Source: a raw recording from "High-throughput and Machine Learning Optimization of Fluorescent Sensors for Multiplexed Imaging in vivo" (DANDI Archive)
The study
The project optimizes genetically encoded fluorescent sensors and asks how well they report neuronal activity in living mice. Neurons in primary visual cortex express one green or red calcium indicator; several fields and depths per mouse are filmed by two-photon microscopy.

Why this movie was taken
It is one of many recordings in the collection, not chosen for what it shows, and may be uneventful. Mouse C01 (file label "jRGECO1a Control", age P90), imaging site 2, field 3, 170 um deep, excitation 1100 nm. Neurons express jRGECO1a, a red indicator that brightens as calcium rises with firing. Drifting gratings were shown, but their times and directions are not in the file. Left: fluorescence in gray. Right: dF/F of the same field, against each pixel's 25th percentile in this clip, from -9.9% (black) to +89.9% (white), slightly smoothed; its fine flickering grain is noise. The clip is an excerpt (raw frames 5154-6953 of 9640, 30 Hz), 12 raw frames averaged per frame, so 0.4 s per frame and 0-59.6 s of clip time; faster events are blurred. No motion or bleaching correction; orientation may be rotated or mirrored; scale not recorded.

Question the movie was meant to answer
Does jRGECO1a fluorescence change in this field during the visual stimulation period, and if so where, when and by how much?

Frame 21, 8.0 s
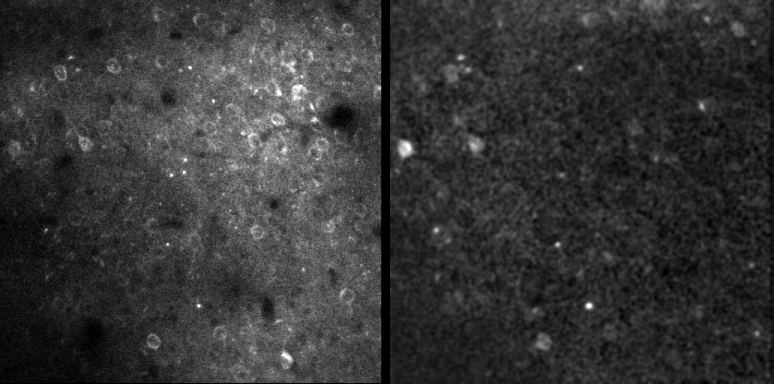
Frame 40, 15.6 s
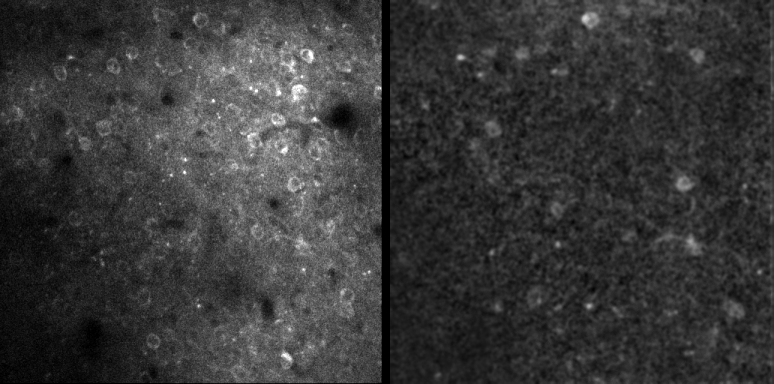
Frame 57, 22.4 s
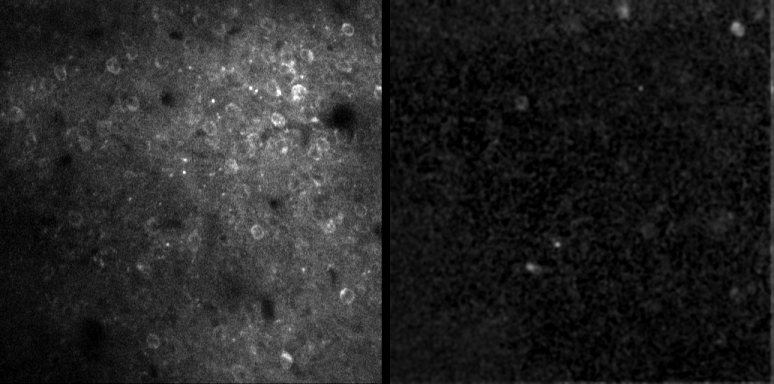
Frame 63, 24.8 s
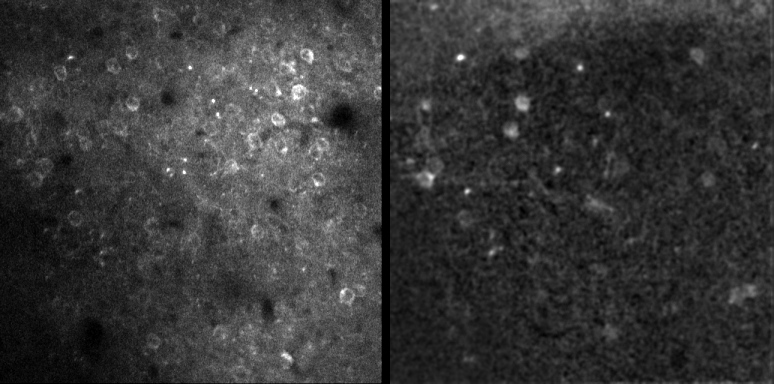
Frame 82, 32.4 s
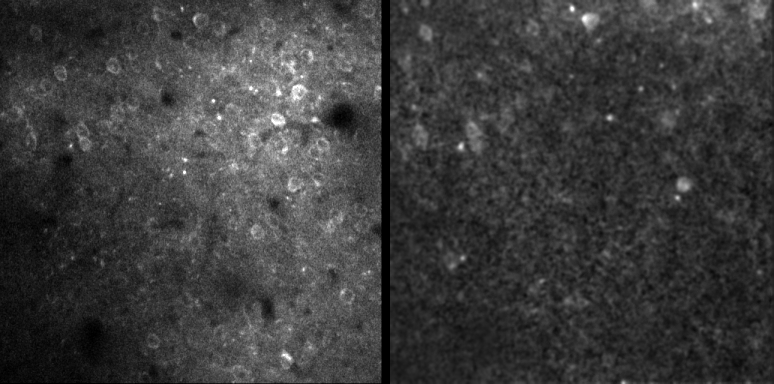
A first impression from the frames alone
Two widely separated puncta repeatedly flare together without their neighbouring somata. Seen in frames: the same two small spots are lit together at 8.0, 24.8, 36.4, 38.8, 52.8, 55.2 and 58.8 s, and weakly at 40.0 s. In many other displayed frames neither is lit (1.6, 6.4, 22.4, 27.2, 34.8, 45.6, 54.4 s). The pairing is not perfect: the first is lit alone at 3.6, 10.0 and 15.2 to 15.6 s, and the second at 25.2 s. The soma beside the first spot saturates at 4.8 s while the spot is dark, so the spot does not simply report that cell. Established knowledge: boutons along one axon load with calcium from the same spikes. Inference: the two may be varicosities of one long axon, or two axons sharing a presynaptic drive, so the field may contain a readable afferent channel separate from local somata. The notes treat compact spots as mostly independent flares. The main alternative is a small focus shift that brings both into plane.

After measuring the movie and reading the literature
Two distant bright spots only partly fire together
Two tiny spots about a third of the picture apart, possibly nerve-fibre swellings, brightened together nine times in a minute, but one of them also brightened 18 times without the other, and the overlap is not clearly more than chance once all the spot pairs that could have been picked are counted.

What could not be tested comes first: the full 30 Hz recording, true depth movement, grating times and axon anatomy are not in these files. The one decisive statistic that could be added, a shuffle allowing for the choice of this pair among many, came out against it.

Nerve fibres carry small swellings, boutons, that fill with calcium when a spike passes. Two swellings on one fibre should flare together, and a reader saw two distant spots doing so. The spots are real: 120 pixels apart, 31% of the field, brightening by 55 to 163%. All seven named co-flares are present and undisplayed frames add two. Nine of nine large S2 flares come within 0.4 s of an S1 flare, where about 4.4 are expected from shifts (p 0.007 for this pair alone). Lateral movement does not explain it: shifts were at most 0.11 pixel and removing them with brightness and a focus proxy did not lower the correlation. The neighbouring cell body is nearly uncorrelated.

The pairing is looser and more one-sided than the shown frames suggest. S1 flares 28 times and on 18 of these no S2 event occurs, although S1 is about as bright. In the first 20 s S1 fires twelve times and S2 joins once. Overall correlation is 0.40, or 0.38 around events, against 0.90 around events for a benchmark distant pair in the same movie. The reverse dissociation is not established: at S2's largest peak S1 is low in that frame but raised just before and after.

Selection matters. When all 67 compact spots are shifted independently, some distant pair looks this good, with as many shared flares, in 12% of shuffles. Averaging twelve raw frames with a one-frame tolerance can also merge events up to about 0.8 s apart.

Two fibres with some shared drive, or a selected coincidence, is therefore the best reading at about 0.75; the data do not separate these two. One fibre with equal loading is unlikely. One-way failure toward S2, or two boutons overlapping at S1, remains possible, especially as correlation reaches 0.75 in the last 20 s and bouton-specific transients on one axon are published in striatum. Bouton identity and any mechanism are inferred, not seen.

Moderately correlated distant pairs exceed shuffles in four of four jRGECO1a fields of this one mouse; a very tight pair appears in two of four. An event-overlap measure shows little excess. Grouping V1 boutons by correlation is established. The record does not mention this pair, and no source paper was found. Little is left as new.

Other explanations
1) One axon, spikes loading both spots equally: 0.05. For: 9 of 9 large S2 events near S1. Against: 18 of 28 S1 events with little S2 signal; event-window r 0.38.
2) One axon with one-way branch or bouton failure toward S2, or S1 being two overlapping boutons, one on S2's axon: 0.17. For: near-nested events; 8 of the 9 co-events after 20 s; bouton-specific transients on one axon are published. Against: S1 centroid differs by about 0.06 px (x) and 0.12 px (y) between shared and solo events, under 2 bootstrap SD, equal S1 brightness, no connecting beads. Axial overlap is not excluded.
3) Focus or lateral shift: 0.02. Against; true z not recorded.
4) Selected coincidence: 0.35, counted inside the best explanation. For: selection-corrected P 0.12. Against: nine separate co-events, single-pair p 0.007-0.02.
5) Neighbouring soma spill, or inert lysosomal jRGECO1a: 0.01. Against: soma r 0.08; flares of 55-163%.

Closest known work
Nearest: PMC8572142 (opened by keyword): dLGN boutons in mouse V1 grouped into axons by event-window correlation, with non-overlapping within-axon and between-axon distributions. Same: V1, compact puncta, gratings, co-activity as the test. Differs: GCaMP-labelled thalamic axons, thousands of boutons, known stimuli; here jRGECO1a, origin unknown, one loosely coupled pair. Left as new: nothing beyond one unidentified pair.
PMC12121936 (opened by keyword): axon ROIs grouped at r=0.8, validation pairs above 0.7 in two environments; hippocampal axons, different sampling.
PMC12488484 (opened by keyword): bouton-specific transients on the same corticostriatal axon; traced axons, other region. It keeps rival 2 alive.
PMC13476559 (opened by keyword): nearby dLGN boutons in V1 share preferences, attributed to common axons.
PMC4846379 (opened by keyword): jRGECO1a forms bright, poorly responsive lysosomal puncta in V1; ours respond strongly.
PMC5792425 (opened by keyword): structural V1 bouton imaging with somatic calcium; no bouton-pair activity in the passages read.

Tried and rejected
First motion script failed, rewritten with a shifted-frame control. The search for linking beads found none: S1's best partner is S2 (0.41), but S2's pixelwise partners include others at 0.46-0.50. Two sources within S1 were not resolved. No clear grating period. Timing is not measurable at 0.4 s; peak lags scatter from -2 to +2 frames. My own earlier reading that S2 flares strongly without S1 at 39.2 s was withdrawn: S1 is raised in the frames before and after. The selection-corrected shuffle came out against a special pair.

